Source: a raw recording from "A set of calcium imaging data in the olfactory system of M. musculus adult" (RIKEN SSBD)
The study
In vivo two-photon GCaMP imaging of the adult mouse olfactory system (sensory neuron cell bodies, their axon terminals in glomeruli, and mitral/tufted cells), comparing activity during nasal airflow and during odors at several dilutions.

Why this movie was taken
It is one of many recordings, not chosen for what it shows. A living, tracheotomized mouse receives valeraldehyde 1:100 (inferred from a file label) for 12 s under artificial sniffing, one cycle per 0.6 s (inferred). Mitral/tufted cells, probably their dendrites in glomeruli (inferred), carry GCaMP3. Both panels show the same 457 x 16 µm strip, 0.66 µm per movie pixel. Top: fluorescence (gray, brighter when calcium rises). Bottom: dF/F against the 48-53 s mean: black no change, red +30%, yellow +80%, white +150% or more, blue -25%, cyan -50%. 249 frames, 0.112 s apart, each averaging 4 scans, cover 48.0-75.8 s of an 81 s recording. Odor onset, about 55 s, is inferred from other trials, not recorded; no breathing trace. No motion or bleaching correction, so shifts, focus change or bleaching can also alter dF/F; the 4 µm blur hides fine detail.

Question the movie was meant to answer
Does fluorescence in this strip change around the odor period, and if so where, when and in which direction?

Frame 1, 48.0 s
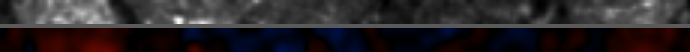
We are probably looking at the glomerular layer of the olfactory bulb, where mitral and tufted cells spread their apical dendritic tufts. Each glomerulus collects axons from sensory neurons expressing one odorant receptor. Those axons release glutamate onto the tufts, while local interneurons hold back both the axon terminals and the mitral/tufted cells. An odor can therefore excite some glomeruli and suppress others, and in other work airflow alone drives rhythmic activity, partly because sensory neurons respond to mechanical force. GCaMP3 reports the resulting calcium in mitral/tufted cells, and valeraldehyde will test which glomeruli in this strip respond, and in which direction.

For now the tissue is in its pre-odor state under artificial sniffing. Two textured patches near opposite ends, each roughly 65 µm across, are about the size of a glomerulus and are probably dense tufts. Both sit modestly above their own baseline mean, while the tissue between them is mixed and slightly below in places. That may be ongoing sniff-driven or spontaneous activity, but one frame cannot separate it from noise or a small shift. The brightest small spots show almost no dF/F, so their brightness probably reflects high indicator content or resting calcium, not a calcium rise now.

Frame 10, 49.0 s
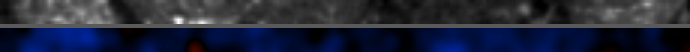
The mitral/tufted tufts in the two presumed glomeruli are rising and falling together before any odor, at roughly the pace of the artificial sniff. Both crest near 48.1 s, fall below baseline by 48.3 s, crest again at 48.7 s and are down by 48.9-49.0 s. That spacing of about 0.6 s matches the sniff cycle, so the elevation in the previous note was probably one phase of a fluctuation rather than a steady state.

If it is neural, each nasal airflow pulse may be driving sensory axons to release glutamate onto both tufts, with calcium clearing between pulses. The tissue between them swings less and slightly later: it was still marginally raised at 48.2 s, as the patches were falling.

The falls take about 0.2-0.3 s, which GCaMP3 can follow, since it releases calcium with a half-time near 0.13 s at 37 °C [PMC4630588]. Two cycles without an airflow trace cannot establish locking, however, and rhythmic tissue or focus movement remains an alternative. No lasting change has occurred.

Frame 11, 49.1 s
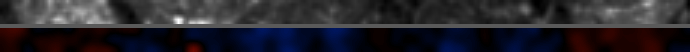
The mitral/tufted tufts in both presumed glomeruli have turned back up together, which continues the pre-odor fluctuation and is not a new response. In one frame (0.11 s) the brighter patch goes from about 10% below baseline to just above it and the other rises a few percent, while much of the tissue between them stays slightly below. If this is neural, an airflow pulse is probably driving glutamate release onto both tufts again, and GCaMP3 is fast enough to show it.

The split between patches and intervening tissue argues against a uniform brightness change. It does not exclude focus movement, which would alter dense, textured tufts most; the visible structures stay in place, so a large sideways shift is unlikely. The brighter patch's last two lows, at 48.3 and 49.0 s, lie about 0.6-0.7 s apart, so the rhythm still fits the 0.6 s sniff, and this rise has probably not yet reached its crest. The swing is no larger than earlier ones, and valeraldehyde is not yet expected.

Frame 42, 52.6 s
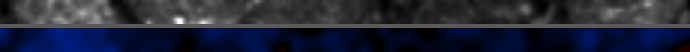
The mitral/tufted tufts keep cycling before the odor, and the two presumed glomeruli follow the same sniff-paced rhythm with only a slight offset in timing. Between 49.1 and 52.6 s both pass through six crests, near 49.2, 49.8, 50.5, 51.0, 51.6 and 52.2 s, one per 0.6 s, each some 15-18% above the preceding low in the brighter glomerulus. That regularity over successive cycles makes locking to the artificial sniff likely. At 51.5 s the glomerulus farther from the brightest spots is already raised while the other is still slightly low, because its tufts turn upward a fraction of a frame earlier. By 52.6 s both are in a trough, deepest in the brighter, densely textured one.

If this is neural, each airflow pulse probably drives both sets of sensory axons, and the small lead may reflect a difference in the timing of their drive or local inhibition. Tilt or focus movement at the same pace could imitate some of it. The low state is not sustained suppression, since each low is followed by a high. Valeraldehyde is not expected until about 55 s.

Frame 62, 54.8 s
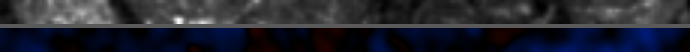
The mitral/tufted tufts are still cycling around baseline and show no odor response, as expected just before the inferred valeraldehyde onset. Both presumed glomeruli recover from the 52.6 s trough, crest near 52.8, 53.5, 54.0 and 54.6 s, and fall clearly below baseline between crests, for example at 53.2 and 53.7 s. By 54.8 s the brighter glomerulus is near baseline and the farther one slightly low.

Airflow-driven glutamate release onto the tufts could produce these swings, which keep to the 0.6 s sniff. The tissue between the glomeruli swings about half as much and lags by less than 0.1 s: at 53.4 s it has not yet risen while the glomeruli are climbing, and it is still up at 54.2 s as the brighter one falls. Its drive or clearance may be slower.

The falls, about 15% over 0.3 s, are within GCaMP3's reach, and the tissue stays within roughly 0.2 µm sideways, so a sniff-driven calcium rhythm is plausible; focus movement is not excluded. An odor response would have to outlast or exceed these swings of 15-20%.

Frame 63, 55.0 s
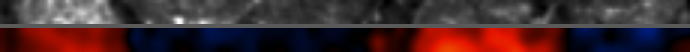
The mitral/tufted tufts now appear to be starting their response to valeraldehyde, strongest in one part of the strip. In a single frame (0.11 s), tissue between the two presumed glomeruli, beside the farther one, rises from near baseline to roughly 20-35% above it, exceeding the earlier swings. This zone is about 95 µm wide and now stands out with a curved edge in raw fluorescence, so what I called intervening tissue probably includes at least one more glomerulus.

Its receptor probably binds valeraldehyde, so converging sensory axons would release glutamate onto all its tufts together. The brighter glomerulus starts at the same moment, reaching about 17% above baseline, roughly twice its pre-odor highs. The farther glomerulus and the tissue around the brightest spots stay slightly low, within earlier fluctuation, so inhibition is not shown.

Sharp borders between neighbours favour glomerulus-specific drive over overall brightening, and the timing fits the inferred onset. Persistence must still rule out a large sniff-linked or focus transient.

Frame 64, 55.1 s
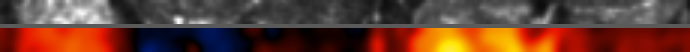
The mitral/tufted tufts are being recruited more strongly and more widely. In 0.11 s the newly active zone more than doubles, from about 20-35% to roughly 45-75% above baseline over most of its width, and the brighter glomerulus climbs from about 17% to 35-45%, far beyond its pre-odor swings. Glutamate from odor-activated sensory axons is probably still building up calcium in both, since a rise this steep is within GCaMP3's reach.

The farther glomerulus turns from slightly low to about 15% above baseline. It may be joining later, through weaker receptor binding or slower drive, but this is only a little more than its sniff-linked highs of up to 10%. The dark gap beside it also rises, perhaps from out-of-focus dendrites and blur from its active neighbour.

Tissue around the brightest spots stays near or slightly below baseline, so the excitation remains selective. Raw structures keep their positions, which argues against sideways movement, but only persistence can rule out a focus transient.

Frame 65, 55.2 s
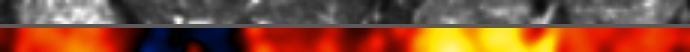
The mitral/tufted tufts are now being excited across most of the strip, with a new territory joining. Tissue between the brightest spots and the strongly active zone, roughly 90 µm wide, jumps from near baseline to about 20-30% above it in 0.11 s. Its sharp edge beside the still-low tissue around the brightest spots suggests another glomerulus, perhaps with weaker or slower valeraldehyde drive. A bright spot at the strip's edge in this territory also brightens; the territory itself has moved by no more than a few tenths of a micrometre, so sideways movement is unlikely to explain its gain.

The strongest zone spreads its high signal across nearly its full width, at roughly 70-95%, so more of its tufts are probably accumulating calcium. The farther glomerulus reaches about 30%, three times its pre-odor highs, making late recruitment likely. The brighter glomerulus gains little, so its rise is slowing. A shared sniff-linked upswing may add to these increases.

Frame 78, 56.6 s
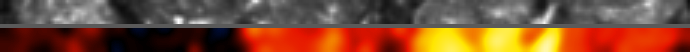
The mitral/tufted tufts sustain most of their valeraldehyde response, riding on the sniff, but one glomerulus is losing its excitation cycle by cycle. The strongest zone crests at about 105% above baseline on average near 55.7 s, with its hottest parts above 120%, and stays above 70% in every trough. The weaker neighbouring territory swings between about 25 and 50%, and the farther glomerulus between about 25 and 45%, so it has been recruited. That persistence over more than two sniffs makes a single focus transient unlikely and supports continuing glutamate drive from odor-activated sensory axons.

Crests of the strong zone and farther glomerulus near 55.8 and 56.4 s match the 0.6 s sniff, probably as each cycle renews odor drive.

The brighter glomerulus crests at about 44% at 55.7 s but only 36% at 56.3 s, and its lows sink from 30 to 20 to 10% by 56.6 s. Its 56.6 s value is thus a sniff trough on a falling trend, not a sudden dropout. Fading sensory drive or growing local inhibition could produce it, and the speed is within GCaMP3's reach. Tissue around the brightest spots remains near baseline, without lasting suppression.

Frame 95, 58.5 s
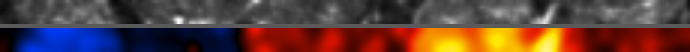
The brighter glomerulus is switching from excitation to suppression while its neighbours stay driven by valeraldehyde. Its tufts rebound from the 56.6 s sniff trough to about 23% above baseline at 56.9 s, but the next crests reach only 9% at 57.5 s and about zero at 58.1 s, while the lows deepen to roughly 20% below by 58.5 s. Because highs and lows sink together, this is more than the earlier swings. Either local interneurons are inhibiting these tufts or their axon terminals, or the sensory drive itself is failing through adaptation or inhibition at the receptor; in other work suppressed mitral/tufted calcium was usually accompanied by a fall in glutamate input [PMC8059884]. Its texture stays in place as it dims.

The strong zone and farther glomerulus crest about 0.6 s apart, within roughly a frame after the brighter glomerulus, so the sniff still paces all three. The strong zone stays high, whereas the farther glomerulus and weaker neighbouring territory decline modestly, perhaps through adaptation. Tissue around the brightest spots dips only slightly.

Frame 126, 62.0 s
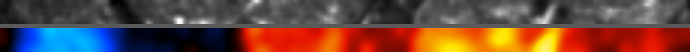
The brighter glomerulus settles into deep, sustained suppression while valeraldehyde keeps its neighbours excited. Its tufts sink from about 20% below baseline to roughly 35-40% below, with most of the drop by 60.3 s and a slower slide after that, and their sniff swing shrinks from about 15% to 2-3%. So large a loss implies that these mitral/tufted cells were active before the odor, probably through airflow drive and spontaneous input, and that this activity is now being removed. Reduced sensory input, by adaptation or receptor inhibition, is a likely cause; interneurons recruited by excited glomeruli could do the same. Bleaching alone would not spare the neighbours, and plain defocus should dim the swing only in proportion, not abolish it.

The strong zone keeps cycling with each sniff while it slowly declines, its crests falling from about 89 to 75% and its lows from 64 to near 55%, so its drive outlasts a gradual adaptation. The weaker territory's crests hold at about 33-37% through 62.0 s, without a steady fall over this interval.

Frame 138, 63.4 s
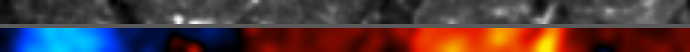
The mitral/tufted tufts are still in their divided valeraldehyde response: the excited glomeruli cycle with the sniff, while the suppressed one stays down. The strong zone, the weaker neighbouring territory and the farther glomerulus crest close together near 62.0, 62.5 and 63.1 s, with troughs between, so the decline at 63.4 s is mainly another trough. Each cycle probably renews sensory glutamate release onto tufts that never fully clear their calcium; the strong zone stays about 45% above baseline even at its lows.

The suppressed glomerulus holds about 40% below baseline with almost no cycling, less than a tenth of its pre-odor swing, although its neighbours still pulse. Lost airflow input, or inhibition strong enough to cancel it, has probably removed its sniff-driven activity. The tissue still carries more than half its resting brightness, so a purely mechanical rhythm should have left a visible swing here. Most of the sniff rhythm in this glomerulus is therefore probably neural. Slow sideways creep is present, but only about half a micrometre.

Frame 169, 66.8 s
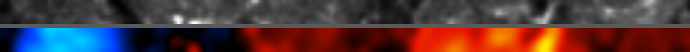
The mitral/tufted tufts hold their divided valeraldehyde response with no new recruitment, and no offset is visible just before the odor's inferred end near 67 s. The strong zone still pulses with every sniff but keeps sinking: its crests fall from about 70 to 60% above baseline and its lows from about 40 to 36%. Crests and lows decline together, so this is a real slow loss rather than a change of sniff phase, probably receptor adaptation or slow inhibition. The farther glomerulus, in contrast, keeps crests of about 25%.

The weaker neighbouring territory cycles between about 8-16% and 19-30%, with its tallest crest at 64.4 s. That is one ordinary sniff-linked volley of sensory input among unequal ones, not a lasting gain.

The suppressed glomerulus stays about 35-40% below baseline, with almost no sniff swing. Lost airflow drive or inhibition therefore shows no sign of fading; its behaviour after odor offset will be informative.

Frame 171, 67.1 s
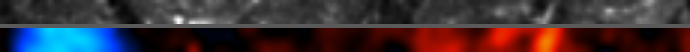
The excited mitral/tufted tufts are losing calcium together as the inferred end of valeraldehyde arrives, and the fall already goes below their recent sniff troughs. In about 0.2 s much of the strong zone drops from about 30-55% above baseline to roughly 12-35%. The weaker territory and farther glomerulus drop from about 12-15% to 5% or less.

The sniff rhythm held to the end, with a crest at 66.6 s, so a fall is expected now. However, the strong zone averages about 23% above baseline, under its lows of about 36% in the preceding cycles, so waning odor drive is probably letting calcium clear further between sniffs. The speed fits ordinary calcium clearance reported by GCaMP3 and needs no movement. A crest near 67.2 s that fails to appear would favour offset.

The suppressed glomerulus stays about 40% below baseline, showing no release from inhibition or return of airflow drive yet.

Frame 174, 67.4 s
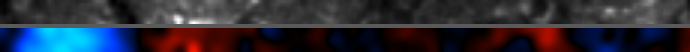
The excited mitral/tufted tufts keep losing calcium instead of rebounding, so valeraldehyde drive has probably ended. The strong zone slides to within about 5% of baseline along a smooth decay with a half-time near 0.4 s, as expected when calcium is cleared without new input. Its bright oblique process, perhaps a dendrite, lags at about 15-20%. The crest due near 67.2 s does not appear there, which favours offset over a sniff trough. The weaker territory is now around baseline and the farther glomerulus dips slightly below it, as expected if sensory axons stop renewing glutamate release.

Tissue around the brightest spots moves the other way, jumping within about 0.1 s to roughly 10% above baseline at 67.2-67.4 s, with patches near 20%. That is well beyond its earlier sniff highs of about 5%. These cells may be released from mild inhibition or driven by the odor's removal, as odor-offset responses do occur among cells of this layer [PMC3578271]; movement could still contribute.

The suppressed glomerulus stays near 40% below baseline, so whatever holds it down outlasts its neighbours' excitation, at least briefly.

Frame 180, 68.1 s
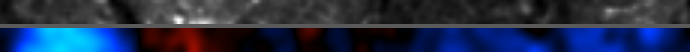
The strongly excited mitral/tufted tufts do not stop at baseline after the odor but sink below it, so valeraldehyde drive has probably ended and a post-odor suppression may be beginning. The strong zone goes smoothly from near baseline to about 10% below by 68.1 s, with no sniff-linked rebound, and its oblique process follows it down. The farther glomerulus falls to roughly 10-15% below, with only a small sniff bump near 67.7 s.

Adapted sensory axons that now respond weakly to airflow, or interneurons that outlast the odor, could remove the activity present before odor. The dip is only slightly beyond the pre-odor lows, so it must persist. Bleaching alone would not spare the weaker territory, which stays near baseline.

Tissue around the brightest spots falls almost to baseline at 67.6 s, crests again at about 13% at 67.8 s and eases to 7% by 68.1 s. It is therefore pulsing with the sniff around a raised level rather than returning to rest. The suppressed glomerulus remains about 40% below baseline, without release.

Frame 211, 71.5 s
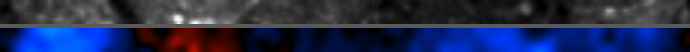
The mitral/tufted tufts in the long-suppressed glomerulus are slowly starting to recover, and their sniff pulsing returns, while the formerly excited glomeruli settle into post-odor suppression. The suppressed tufts stay about 40-45% below baseline until roughly 69.2 s, then climb to about 25-30% below by 71.5 s, with small crests near 70.1, 70.8 and 71.3 s that grow as the mean rises. Airflow input is probably reaching them again, or their inhibition is fading, some seconds after the inferred odor offset.

The strong zone deepens from about 10% to 15% below baseline and stays there, flat, without the sniff swing it had before odor. The farther glomerulus pulses between about 7 and 18% below. Adapted sensory axons would explain the strong zone's loss of both level and rhythm, and glomeruli do stay less responsive after prolonged odor in other work because peripheral input is reduced [PMC4585128]; lingering inhibition is also possible. Its opposite course to the recovering glomerulus argues against bleaching or uniform defocus.

The weaker territory remains near baseline. Tissue around the brightest spots stays modestly raised and keeps pulsing with the sniff.

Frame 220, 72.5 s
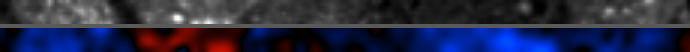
The mitral/tufted tufts in the long-suppressed glomerulus are strengthening their sniff-paced activity as their suppression lifts. Their signal sits just under 30% below baseline at 71.7-71.8 s, rises to roughly 20% below by 72.0 s, dips again at 72.3 s and reaches about 12% below at 72.5 s. The crests, about 0.6 s apart, fit the artificial sniff, and the second is higher. Returning sensory input or fading inhibition probably lets airflow drive calcium into these tufts again, which supports active suppression over permanent signal loss.

Tissue around the brightest spots crests with both highs, and a bright spot at the strip's edge brightens with it. The spot may share the tissue's sniff-driven calcium, though sub-micrometre movement could add to it.

The strong zone remains about 15% below baseline with almost no cycling, so its tufts probably still lack airflow drive through adapted sensory axons or lingering inhibition. The farther glomerulus stays mildly low but keeps swinging by nearly 10% per sniff, so recovery differs between glomeruli.

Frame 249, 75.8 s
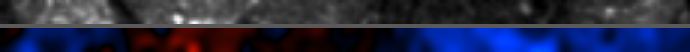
The mitral/tufted tufts end the recording only partly back to their pre-odor state. The long-suppressed glomerulus has regained its sniff rhythm and most of its signal: its crests climb from about 9% below baseline at 73.1 s to slightly above it at 74.9 and 75.6 s, and its lows rise from 24% below at 72.9 s to 13% below at 75.4 s. The final value, about 8% below, is one falling phase of that cycle. The swing is nearly its pre-odor size, so airflow drive has probably returned and suppression has mostly lifted. The tissue has crept sideways by up to about a micrometre, so a small focus change may contribute.

The strong zone stays about 15% below baseline, over 8 s after the inferred odor offset, and still shows almost none of its pre-odor sniff swing. Adapted sensory axons could explain losing both level and rhythm; lingering inhibition is also possible, and slow drift or bleaching alone should not abolish the rhythm. The farther glomerulus keeps cycling around 10% below, without sinking further. The weaker territory hovers around baseline.

Tissue around the brightest spots remains modestly raised and pulsing, with crests near 10%. Overall, valeraldehyde excited some glomeruli and suppressed another, and the two opposite responses left different aftereffects.

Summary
In the olfactory bulb, sensory axons excite mitral/tufted tufts within glomeruli while local interneurons restrain both, so an odor can raise calcium in one glomerulus and lower it in another. Before odor (48-54.8 s), tufts in the presumed glomeruli swing by roughly 15-20% once per 0.6 s sniff, probably mostly through airflow drive. From 55.0 s valeraldehyde strongly excites one zone, which averages about 105% above baseline at its 55.7 s crest, its hottest parts above 120%. The brighter glomerulus rises with it, and the farther glomerulus and a weaker territory follow by 55.2 s. The strong zone stays raised, cycling with the sniff and declining steadily to crests of about 60%. The brighter glomerulus instead loses its excitation cycle by cycle from about 56 s, is below baseline by 58 s and settles 35-40% below by about 62 s with its sniff swing almost gone, through lost sensory drive or inhibition. Excitation collapses from 66.9 to about 67.6 s, near the inferred odor end, while tissue around the brightest spots jumps to about 10% above baseline. The strong zone then sinks about 15% below baseline and loses its sniff swing. The suppressed glomerulus stays low until about 69.2 s, then recovers with growing sniff pulses, to swing between about 13% below and slightly above baseline by 75-76 s.

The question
Yes: mitral/tufted fluorescence changes around the odor period, in both directions and by place. The strong zone increases (55.0 and 58.5 s), and less strongly the weaker territory and farther glomerulus from 55.1-55.2 s, returning to around or slightly below baseline by 67.4-67.6 s. The brighter glomerulus increases briefly (55.0 s), then decreases (58.5 and 67.4 s). Tissue around the brightest spots hardly changes during the odor but rises when it ends and stays raised, pulsing with the sniff. At 75.8 s the strong zone is below baseline and the brighter glomerulus mostly recovered. Three further valeraldehyde trials in the same strip repeat all of these directions, so chance movement or drift is an unlikely explanation. The neural cause is answered only partly: onset is inferred, there is no blank and no airflow trace.

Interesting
First, the brighter glomerulus switches from excitation to suppression within about 3 s and loses more than nine tenths of its sniff-paced swing. Delayed inhibition could overtake its sensory drive, or that drive could fail through adaptation or receptor inhibition; elsewhere, suppressed mitral/tufted calcium usually came with reduced glutamate input [PMC8059884]. I am confident of the reversal, but not its cause. Imaging sensory terminals or glutamate alongside tufts, with interneurons silenced, would separate the two.

Second, the two responses leave different aftereffects: suppression outlasts the inferred odor by about 2 s and then lifts, whereas the strong zone stays about 15% below baseline, without its sniff rhythm, to the end. Loss of level and rhythm together suggests adapted sensory axons that no longer respond to airflow, and peripheral adaptation after prolonged odor is known [PMC4585128]; lingering inhibition is an alternative. My confidence in the effect is fairly high, in the cause moderate to low. Longer recordings with clean-air trials and terminal imaging would test it.

Third, the weaker territory and farther glomerulus join about 0.1-0.2 s after the strong zone and brighter glomerulus. Before odor the farther glomerulus slightly leads the strong zone in the sniff cycle, so its late recruitment is not simply sniff phase. Lower receptor affinity or slower drive could explain it. My confidence in the order is fairly high, in its cause low. A dilution series with recorded airflow should show whether latency depends on concentration.

